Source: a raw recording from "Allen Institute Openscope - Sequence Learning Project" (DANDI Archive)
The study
Head-fixed mice on a running wheel passively watch three 2 s natural movie clips (A, B, C). Multi-plane two-photon imaging of four visual cortical areas, before, during and after training on the sequence A-B-C, asks whether neurons come to predict a learned sequence, and whether this is common to several areas.

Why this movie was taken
It is one of many recordings and was not chosen for what it shows, so it may be uneventful. Awake female mouse 686385 (158 days, Cux2-CreERT2;Camk2a-tTA;Ai93) expresses GCaMP6f, which brightens when a cell fires, in upper-layer excitatory neurons. Anteromedial visual cortex (AM), 275 µm deep, 69 min into a training session with no earlier one on record: clips and grey screen in random order, after 500 A-B-C repeats. Stimuli change every 2 s, back to back (first onsets: A -1.2, B 0.8, B 2.8, A 4.8, grey 6.8 s). Recorded running speed is 0 throughout. Left: fluorescence, fixed contrast. Right: dF/F against each pixel's median in this clip, 0% black to +35% white, so decreases are invisible. Flickering speckle is noise. 142 frames over 59.26 s (about 0.42 s apart), each averaging 4 raw frames; 1.19 µm per pixel; motion-corrected, cropped, shrunk, smoothed.

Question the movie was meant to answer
Does activity in this field change during the minute, where and when, and does any change relate to the clips or grey screen?

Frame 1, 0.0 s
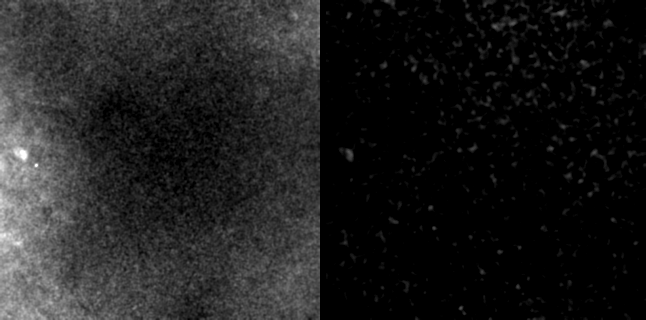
Excitatory neurons of the upper cortical layers are being watched here in AM, a higher visual area. At 275 µm the plane probably lies in deep layer 2/3 or near layer 4. When one of these cells fires, calcium enters through voltage-gated channels and binds GCaMP6f, so brief spiking becomes a fluorescence rise that decays over several hundred milliseconds. Axons and dendrites between the cell bodies add a diffuse neuropil signal. Neurons in AM are driven by visual input and, in other work, also by arousal and locomotion; this mouse is stationary. After 500 A-B-C repeats, random order separates responses to a clip from responses to its place in the learned sequence.

About 1.2 s into clip A, the population looks quiet. Resting fluorescence is concentrated along one side, where a compact bright body, probably a soma, sits in hazy neuropil; the tiny bright point beside it is too small for a soma. That body is modestly above its own median, perhaps from weak or decaying activity. The dim centre may lie under a vessel or hold little indicator, so silence there is uninformative. The denser dF/F speckle in one corner forms no cell-shaped patches and is probably noise, though a slight neuropil rise is possible.

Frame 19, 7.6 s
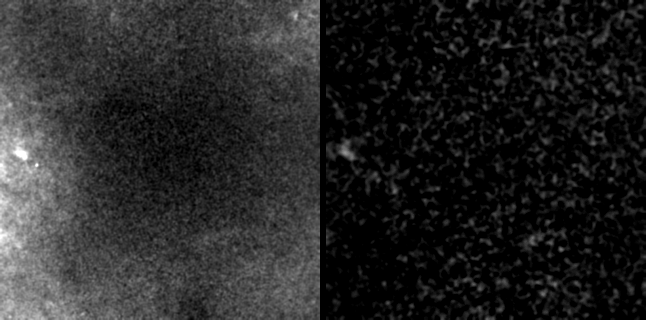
Individual AM neurons fire sparsely here, each in a brief burst rather than as part of a population volley. One soma is already bright at 0.8 s, just as the first B begins, peaks at 1.3 s and fades by about 2.5 s. Its rise leaves little time for B to drive it, and it stays silent through the second B. A neighbouring soma lights briefly at 2.1 s and more strongly at 3.4 s, 1.3 and 0.6 s into the two Bs, so its timing does not repeat exactly. A source cut by the edge is active at 4.2-4.6 s. Another soma, in the dim centre, fires at 5.9-6.7 s, from 1.1 s into A; it was silent at that point of the earlier A. Single events cannot separate clip responses from spontaneous firing, but the dim centre does hold working indicator.

After grey begins, the resting soma is up again, but its neighbouring point dims, so a small focal shift could explain this as well as firing. The weak speckle has spread across the field since about 6 s, starting before grey: perhaps slow neuropil activity or a baseline shift.

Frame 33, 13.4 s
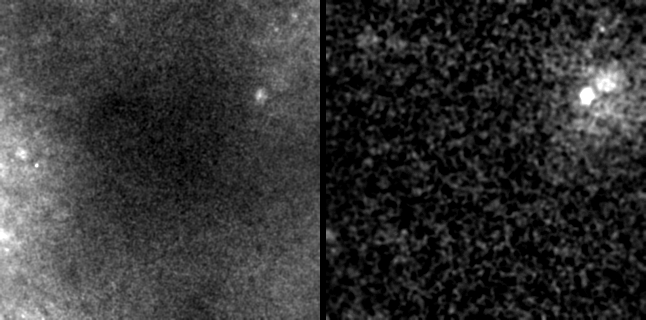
A local group of AM neurons has just become active together, the first event here that reaches beyond isolated cells. At 13.4 s one soma brightens strongly beside a softer patch, within a glow reaching several cell diameters. The glow probably reflects calcium in nearby axons and dendrites, though out-of-focus light from active cells above or below could add to it. None of this is visible at 12.6 s, and only a trace of glow at 13.0 s, so the rise follows the 12.8 s switch from grey to B by a few tenths of a second. This suits a visual response, but one event cannot establish it.

Before that, separate cells fire. A soma beside the bright neuropil is already up at 8.8 s, as B begins, peaks strongly at 9.2 s and is gone by 10.1 s; a source cut by the edge and a small distant one are active over the same second. An elongated, probably dendritic process lights at 10.1-10.5 s during B, fades by 11.3 s, then fires more strongly at 11.8-12.6 s on the grey screen. Changing clip content is therefore not needed for activity here. The weak speckle does not build with these bursts, so it is more likely noise or baseline than neuropil activity.

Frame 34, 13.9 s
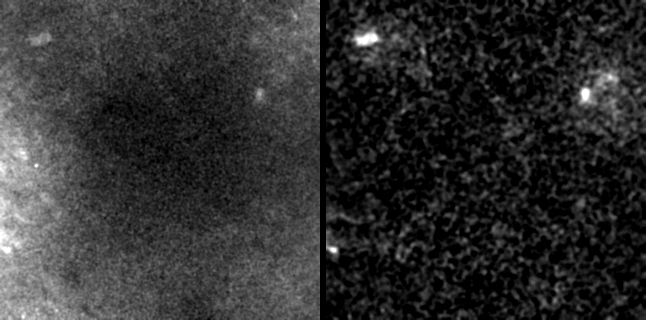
The local burst is already dying away, so those AM neurons probably fired one short volley rather than entering sustained activity. By 13.9 s the surrounding glow has about halved, while the soma and the soft patch beside it keep roughly two thirds to three quarters of their signal. Calcium pumps and buffers probably clear thin neurites first; the soma and patch persist because they started higher or fired longer.

Activity has also appeared across the field, 1.1 s after the switch to B. An elongated source, perhaps two touching somata or a soma with its dendrite, lights strongly from a faint glow at 13.4 s, so its calcium rise probably began as the first group peaked. This staggered timing fits cells driven by different moments of the clip, but also independent spontaneous firing.

A small source at the opposite edge brightens while the resting soma nearby dims. The same spot was lit at 6.7 s, so it may be a neurite or a small part of a cell that fires repeatedly, although slight focal movement may contribute.

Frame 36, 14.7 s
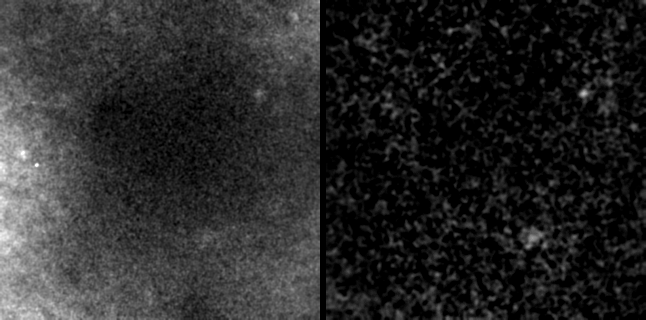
The AM volley fades while its stimulus, B, is still on, so these neurons probably fired to a brief moment of the clip or spontaneously, rather than throughout the 2 s. By 14.3 s the elongated source has dropped to a faint remnant, and by 14.7 s it is nearly gone. The first soma falls to a weak spot by 14.3 s, and only a small one remains at 14.7 s. This stepwise decline fits GCaMP6f decay after firing stops.

The soft patch beside the first soma is still an arch at 14.3 s and nearly gone at 14.7 s. It looks wider than one soma, so active neuropil or several out-of-focus cells seem likelier than a single neighbour.

The small edge source drops in one step, which fits GCaMP6f decay from a weak signal as well as focal movement. A diffuse patch appears elsewhere at 14.7 s, about 1.9 s after the switch. The same place was faintly raised at 9.2 s, 0.4 s into an earlier B, so it may be a weakly active or out-of-focus cell, but two faint appearances at such different delays do not link it to the stimulus.

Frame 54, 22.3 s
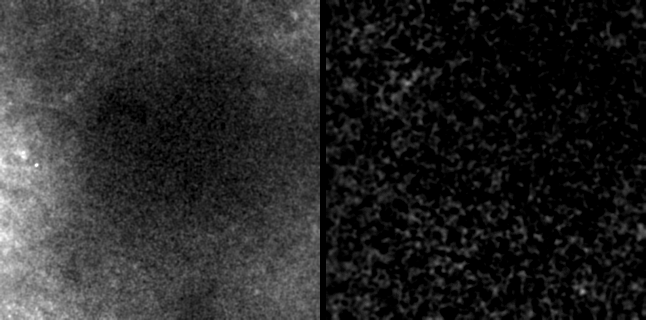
AM returns to sparse firing by single cells, and the local volley does not recur. The last trace of the volley soma is gone by about 16 s, and the diffuse patch by 15.1 s.

At 16.8 s two well-separated somata near one edge brighten strongly in the same step, one of them with a short process that is probably a dendrite. One was already rising faintly at 16.4 s, still on the grey screen, and the peak coincides with the switch to A, too early for most of this signal to be a response to A. Both fade within about 1.3 s. They may share an input active late in the grey period, or coincide by chance. The corner soma has a faint resting signal before and after, so a cell already in the plane probably fired.

Another source, cut by the field's edge, lights at 19.3 s, 0.5 s after a switch to C, and keeps a weak signal to 21.0 s, so its burst was probably larger or longer. The same edge site was active around 9 s, in a B, so it is not tied to one clip.

At 22.3 s no soma is clearly active. The weak speckle rises and falls across the field without following these bursts, which favours noise or baseline shifts over neuropil activity.

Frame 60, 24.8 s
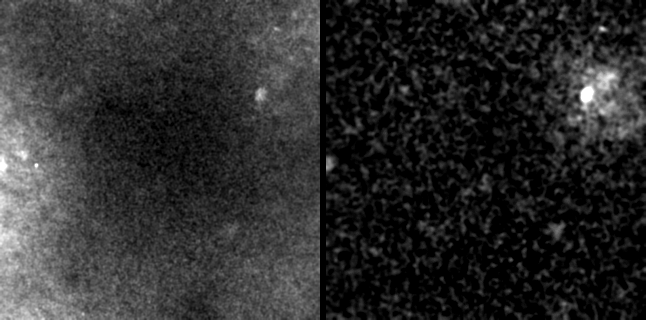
A second local AM volley begins at 24.8 s, at the same place as the first: the same soma brightens strongly with the same soft patch beside it, inside a glow more than 100 µm across. These neurons are therefore recruited together repeatedly. The glow lies mostly to one side of the soma, so it probably comes from neighbouring neurites or out-of-focus cells, not only from that soma's own dendrites. A faint source is already at the soma's position at 24.4 s, late in A and before the 24.8 s switch to C, so firing probably began before C appeared, though C may have added to the rise. The first volley arose in B, so the same group is not reserved for one clip; internally generated activity is also possible.

Another soma fires alone earlier, brightening at 23.5 s, 0.7 s after the 22.8 s switch to A. Its ring shape at 24.0 s fits cytoplasmic GCaMP6f around a dimmer nucleus, and it fades slowly to a faint patch by 24.8 s. A source cut by the opposite edge brightens at 24.8 s, but one view cannot tie it to the volley.

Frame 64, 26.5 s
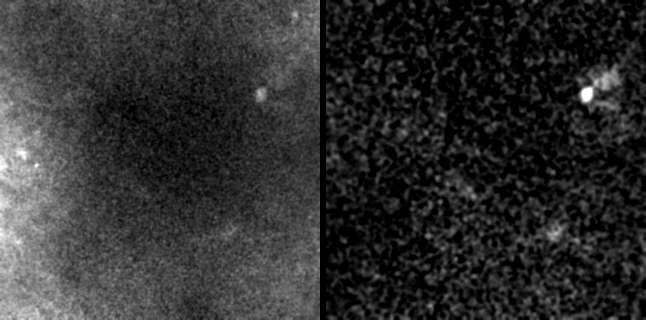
The second AM volley peaks at 25.2 s, 0.4 s after the switch, then shrinks back to a core. The glow and its brightest patch both strengthen up to that moment, so the new stimulus may have boosted activity that had already begun, although internally generated firing could have kept building. The glow falls sharply by 25.6 s and is almost gone at 26.5 s, suggesting that the surrounding neurites and out-of-focus cells stopped firing together. The patch beside the soma fades more slowly into irregular haze wider than one cell, so it probably mixes neuropil with blurred somata.

The soma outlasts them, still strongly active at 26.5 s. Its raw fluorescence holds through 25.6 s before dimming, which suggests continued spiking or a large calcium load clearing slowly; dF/F saturates, hiding the exact course. The soma that fired alone at 23.5 s disappears at 25.6 s and faintly returns, through weak firing or small focal shifts. The edge source lasts only one view, making a link to the volley unlikely.

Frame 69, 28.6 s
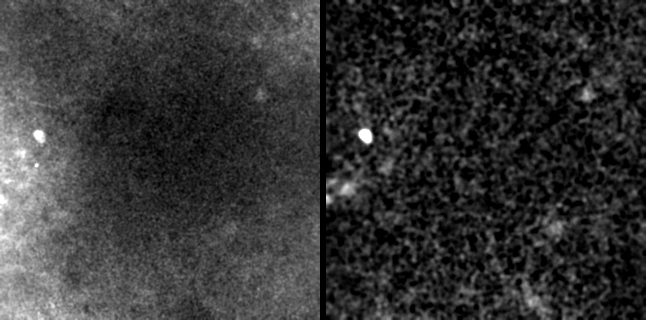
AM activity passes from the last cell of the second volley to another neuron, which fires while the screen is grey. Beside the bright neuropil, a soma is faint at 28.2 s and strongly lit at 28.6 s, so its calcium rose mostly within one step. It is the same soma that fired at 9.2 s, early in a B. Now it peaks 1.8 s into the grey period that began at 26.8 s, when no clip content is changing, so this burst is probably spontaneous or internally driven. Firing once at the start of B and once late in grey, this cell shows no consistent tie to a clip.

An irregular patch and a source cut by the edge also appear nearby at 28.6 s. The resting soma between them and the firing cell dims, so slight focal movement may contribute to these weaker signals.

The volley soma fades gradually, leaving a weak remnant at 28.6 s. This decline, over more than 3 s since the volley peak, is slow for GCaMP6f and suggests that spiking tapered off rather than stopping abruptly. Its neighbouring haze is nearly gone.

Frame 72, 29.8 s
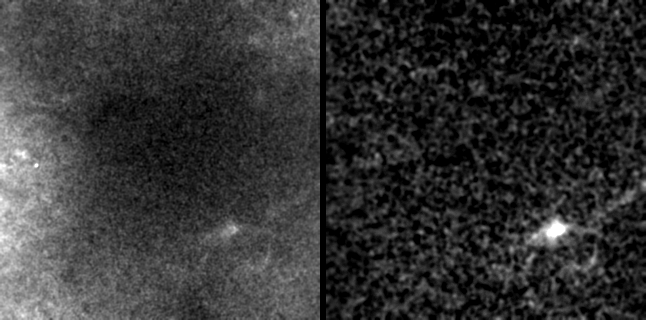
The neuron that fired alone at 23.5 s fires again, more strongly, at 29.8 s, and its calcium signal reaches beyond the soma. This burst comes 1.0 s into B; the earlier one came 0.7 s into A, so it is not selective for one clip. The bright body tapers on one side, probably into a proximal dendrite. A curved thin process nearby and a streak running toward the field's edge light in the same view. They may be neurites of this cell or of others active with it; no continuous connection is visible. Its soma is weakly lit at 28.2 s, and an elongated haze runs through the site at 29.0 s and weakens by 29.4 s, so weaker activity came first, but the strong rise takes one step. It lacks the broad glow of the two volleys.

The soma that lit at 28.6 s stays strong at 29.0 s, across the switch from grey to B, then falls to a faint remnant at 29.4 s and is gone by 29.8 s. It declined at a similar rate after its 9.2 s burst, as expected of GCaMP6f once spiking stops. The irregular patch and edge source near it have mostly faded by 29.0 s.

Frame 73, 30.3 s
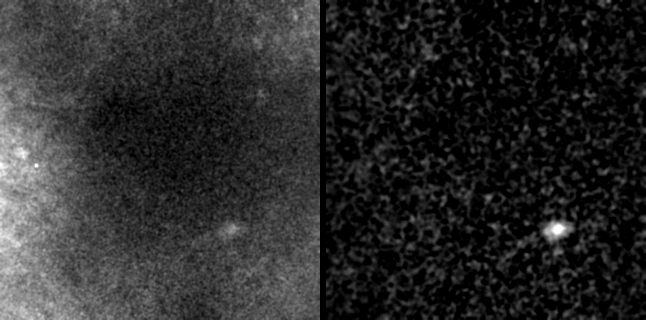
The AM neuron that fired at 29.8 s is already losing calcium, and its signal retreats to the soma while the 28.8 s stimulus is still on. By 30.3 s a smaller bright core sits within a dimmer, rounder body, and raw fluorescence has fallen too, so the cell probably fired a brief burst rather than through the whole 2 s.

The curved process and the streak toward the edge are gone, and the taper has mostly vanished apart from a possible faint trace. Thin neurites have much membrane for their volume, so they generally clear calcium faster than a soma, and their weaker signals also reach the noise sooner. Their shared loss fits neurites of this cell, or of others active with it, but does not prove a connection. A slight focal shift could also hide thin processes and round the soma's outline.

No other neuron clearly fires, so this burst has not grown into a local volley.

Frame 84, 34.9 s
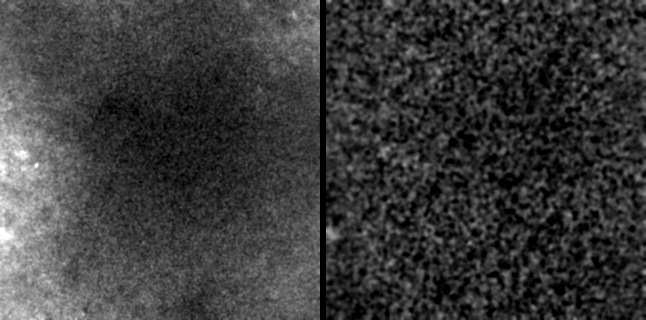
AM falls quiet for several seconds. The neuron that fired at 29.8 s is down to a faint trace at 31.1 s and gone by 31.9 s, so its spiking probably stopped soon after 30.3 s and calcium then cleared. No soma clearly fires from 31.1 to 34.0 s, although C starts at 30.8 s and again at 32.8 s; a patch cut by the field's edge around 32 s is too faint to call firing. A clip onset alone is therefore not enough to recruit these cells reliably. In this mouse line many single spikes escape detection even in sharper images (PMC8060029), so isolated spikes could be missed.

At 34.5 s the signal rises across nearly the whole field and reaches about 6% by 34.9 s, unlike either local volley. It begins before the 34.8 s switch to B, so B did not start it. The rise is nearly equal in dim and bright tissue, and the tiny point beside the resting soma stays compact, so sideways brain movement does not explain it. A small depth or optical change, or synchronous neuropil activity, remains possible. A source at the edge of the bright neuropil also brightens, where a cell fired at 19.3 s, so it may be firing again.

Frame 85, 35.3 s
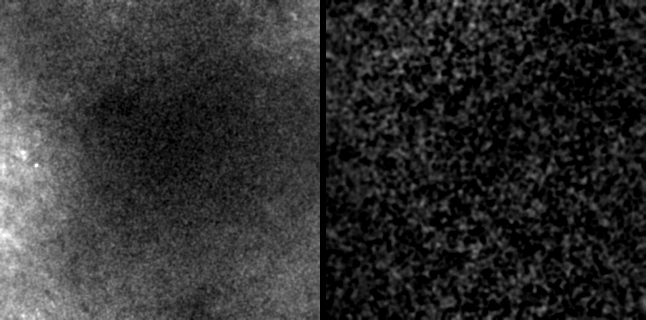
AM shows no population response as the field-wide rise subsides: by 35.3 s the weak dF/F signal has about halved across the field, and no soma inside the field has been recruited. The rise therefore did not grow into firing that this plane can resolve. Its fall is as uniform as its onset, which suits a change shared by the whole field, such as a small depth or optical shift, but does not exclude neuropil activity, because a weak GCaMP6f signal can also fade into noise within 0.42 s. The tissue stays in place sideways throughout.

The source at the edge of the bright neuropil also fades, over about a second from its first faint rise. A weak burst by the cell that fired there earlier would look like this, as would a brief shift into view.

An arousal change could accompany such a rise, but nothing here measures arousal beyond zero running speed. About 0.5 s after the 34.8 s switch to B, no neuron clearly responds, although a later response remains possible.

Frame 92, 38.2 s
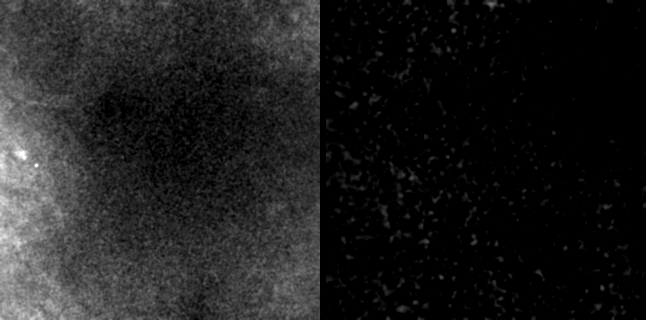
AM stays nearly silent at the level of single neurons: no soma inside the field clearly fires through the rest of the 34.8 s stimulus or the first 1.4 s of the 36.8 s one. A tiny spot at 37.4 s lasts one view. A weak patch cut by the field's edge at 37.8 s and fading by 38.2 s could be a cell or neurite just outside, as could a source on another edge at 37.0 and 37.8 s.

The background does change. A weak dF/F rise appears at 36.1 s, strongest over the indicator-rich neuropil, and recedes unevenly until most of the field lies at or below its median by 38.2 s. Noise alone would leave about half the pixels above median, so a shared baseline shift is involved. Reduced neuropil activity is possible, but a thin process becomes visible beside the bright neuropil as the field dims, so a small focal shift is at least as likely. The rise starts well before the 36.8 s switch, so that stimulus did not cause it.

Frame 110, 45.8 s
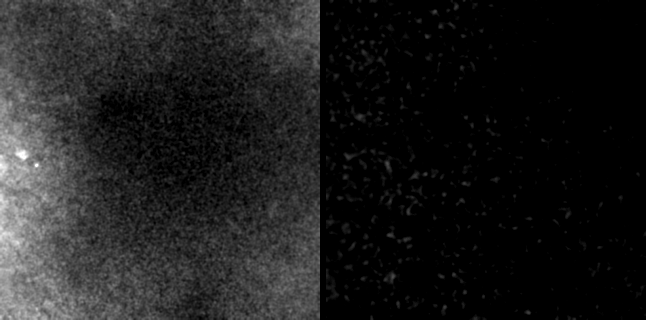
The AM network stays mostly silent, through two Cs and a grey period, until B starts at 42.8 s. At 43.3 s, 0.5 s into B, one soma brightens modestly and a second, well separated, shows a faint ring, as expected of cytoplasmic GCaMP6f around a dimmer nucleus. At 43.7 s a small spot at the second site and another near the bright neuropil are lit, and all are gone or nearly so by 44.1 s. Each probably fired a small, brief burst. B is then repeated at 44.8 s: at 45.4 s, 0.6 s in, the first soma rises weakly again, with a different small patch elsewhere. These delays are compatible with visual drive early in B, but signals this weak, seen twice, cannot show it.

Weak dF/F also jumps by about 6% across nearly the whole field between 42.9 and 43.3 s, after its low in late grey, and falls again by 45.0 s although B is still being shown. A small focal shift could have lifted all the signals at 43.3 s; widespread neuropil activity with arousal remains possible.

The background also rises at 39.5 s, with a small source near one edge. These swings are not shown to follow the stimuli.

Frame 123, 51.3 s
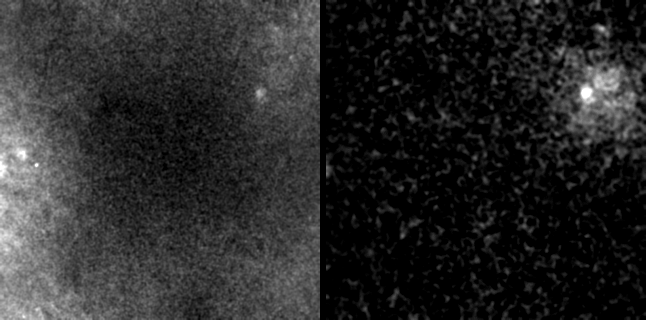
Three groups of AM cells become active in turn, ending in a third local volley. A soma near the bright neuropil begins to rise at 47.1 s, 0.3 s after the switch to A, and fires strongly at 47.5 s within a small halo, probably its own dendrites or nearby neurites. After a partial fall it fires a second burst at 48.3 s, together with a smaller source beside it, so the two may be connected parts or partner cells. A weak somatic remnant lasts to 50.4 s, so a few later spikes probably follow.

The resting soma rises modestly at 47.9-48.3 s and more sharply at 49.6-50.0 s, 0.8-1.2 s into C. This is more convincing firing than its earlier changes, although the neighbouring point looks slightly fainter. A source cut by the edge, last lit at 4.6 s, is weakly active at 47.9-49.2 s.

At 51.3 s, 0.5 s after B starts, the soma of the first two volleys lights again, with the same patch and a glow more than 100 µm across, almost absent at 50.9 s. Two of its three volleys thus began about half a second into B, which suggests visual drive, but B was shown seven other times since the movie began without a volley and the second arose at a switch from A to C, so any such drive is unreliable.

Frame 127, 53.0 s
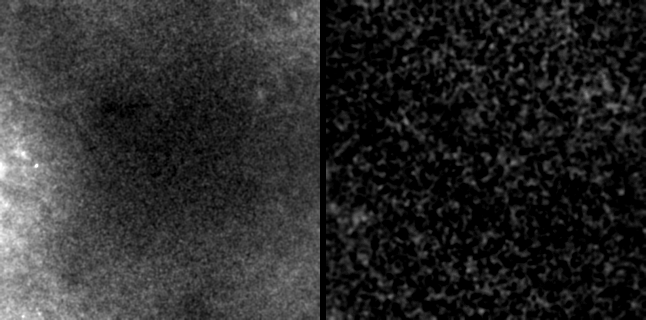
The third AM volley dies away before its stimulus, B, ends at 52.8 s, so these cells probably fired briefly near its start rather than throughout. The surrounding glow more than halves within one step, by 51.7 s, while the soft patch and the soma hold. The soma shrinks at 52.1 s and is only a trace at 53.0 s. This smooth fall over about 1.7 s fits GCaMP6f clearing after a burst, with perhaps a few late spikes, and is faster than the same soma's decline after the second volley, so it probably fired for longer then. All three volleys thus lose their diffuse signal before the soma's, as expected if neurites clear calcium faster or start nearer the noise.

The small edge source beside the bright neuropil lights at 51.7 s and fades by 52.5 s. It also lit just after the first volley peaked, but not after the second, and at times without a volley, so it is probably independent. Another small source is lit at 52.1 s, where similar signals appeared at 9.7 and 23.5 s; it probably fires again, though a focal shift may contribute. At 53.0 s, only 0.2 s after the switch to A, it is too early to judge a new response.

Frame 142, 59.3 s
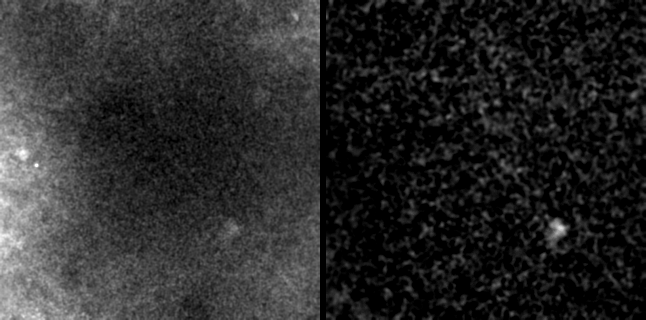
A local AM site becomes active in steps, and the neuron that fired at 23.5 and 29.8 s fires again. A small spot at 55.1 s, 0.3 s into B, grows into a soft patch by 55.5 s, probably a neighbouring or out-of-focus cell, since it sits one to two soma widths from the later peak. By 56.7 s the neuron's own soma is also lit, with a faint streak toward the field's edge, so its firing began at or just before the switch to C at 56.8 s. The signal dips at 57.2-57.6 s, then the soma fires strongly at 58.0-58.4 s, from 1.2 s into C.

Its taper, the curved process and the streak closely match the burst at 29.8 s, as does the preceding haze, so those processes are probably its own neurites, or belong to a consistent partner. Having now fired in A, B and C at different delays, and risen before C began, this cell shows no sign of following one clip.

At 54.2 s, 1.4 s into A, the corner soma that fired at 16.8 s gives another brief burst; its former companion hardly changes, so their earlier pairing was not fixed. By 59.3 s only the soma of the last burst remains, much weaker, as calcium clears. Weak field-wide dF/F also rises, resembling the earlier baseline swings.

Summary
AM's upper-layer excitatory neurons convert spiking into calcium entry, which GCaMP6f reports as a fast rise and slower decay. Over this minute they fired sparsely: most events were single somata brightening briefly, as at 1.3, 5.9, 9.2, 16.8, 28.6 and 47.5 s, with a near-silent spell around 31–43 s.

Three local volleys, peaking at about 13.4, 25.2 and 51.3 s, came from the same place: the same soma lit beside the same soft patch within a glow more than 100 µm across, probably nearby neurites and out-of-focus cells. The glow always faded before the soma. The soma's decay took more than 3 s after the second volley but about 1.7 s after the third, so spiking probably tapered off after the second.

Other cells also recurred. One neuron fired at 23.5, 29.8 and 56.7–58.4 s, the two stronger bursts with the same taper and thin processes; another fired at 9.2 and 28.6 s, and a corner soma at 16.8 and 54.2 s. Weak field-wide swings, as at 34.5–34.9 and 43.3 s, recruited few or no somata.

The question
The movie answers this partly. Activity clearly changes: a limited set of cells fires repeatedly at fixed sites, and one local group is recruited three times. A relation to the clips is not shown. Onsets are spread evenly through the 2 s stimulus period, as expected without locking to the switch. Two volleys began about half a second into B, but the second appeared at a switch from A to C, faintly before C began, and most Bs brought none. One recurring neuron fired in A, B and C; another at the start of B and late in grey. More events fell in A and B than in C, but most C presentations lie in the quiet spell and the excess is no longer convincing once a short response delay is allowed. Grey does not silence the field: a process was active at 11.8–12.6 s, a soma was rising at 16.4 s, and another fired strongly at 28.6 s. Firing tied to a moment within a clip could still be missed, since each clip appears only a few times. Nothing here tests sequence prediction.

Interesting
1. One volley site recurs three times with the same layout, which suggests a fixed local group of cells and neurites recruited together. I am confident that the place is the same, but not that several cells spike; one cell's own arbor or out-of-focus light could contribute. In a recording of the same field three days later, the same soma and patch again light together. Faster volumetric imaging, with sparse labelling, could separate these.

2. The neuron of 29.8 and 58.0 s shows the same streak and curved process each time, and again in a recording of the same field six days later, so these are probably its own neurites or a lasting partner's. A softer site on its tapered side, lit at 9.2, 14.7 and from 55.1 s, may be a second cell. Tracing the cell in a z-stack and aligning its events to clip frames over many repeats would test connection and tuning.

3. Field-wide swings occur without running. Those at 34.5 and 43.3 s affect dim and bright tissue almost equally and come without sideways movement, while the one at 36.1 s is strongest over the indicator-rich neuropil, so they may differ in cause. Depth or optical changes and arousal-linked neuropil activity all remain possible. Pupil and face video, plus a calcium-independent reference fluorophore, would distinguish them.

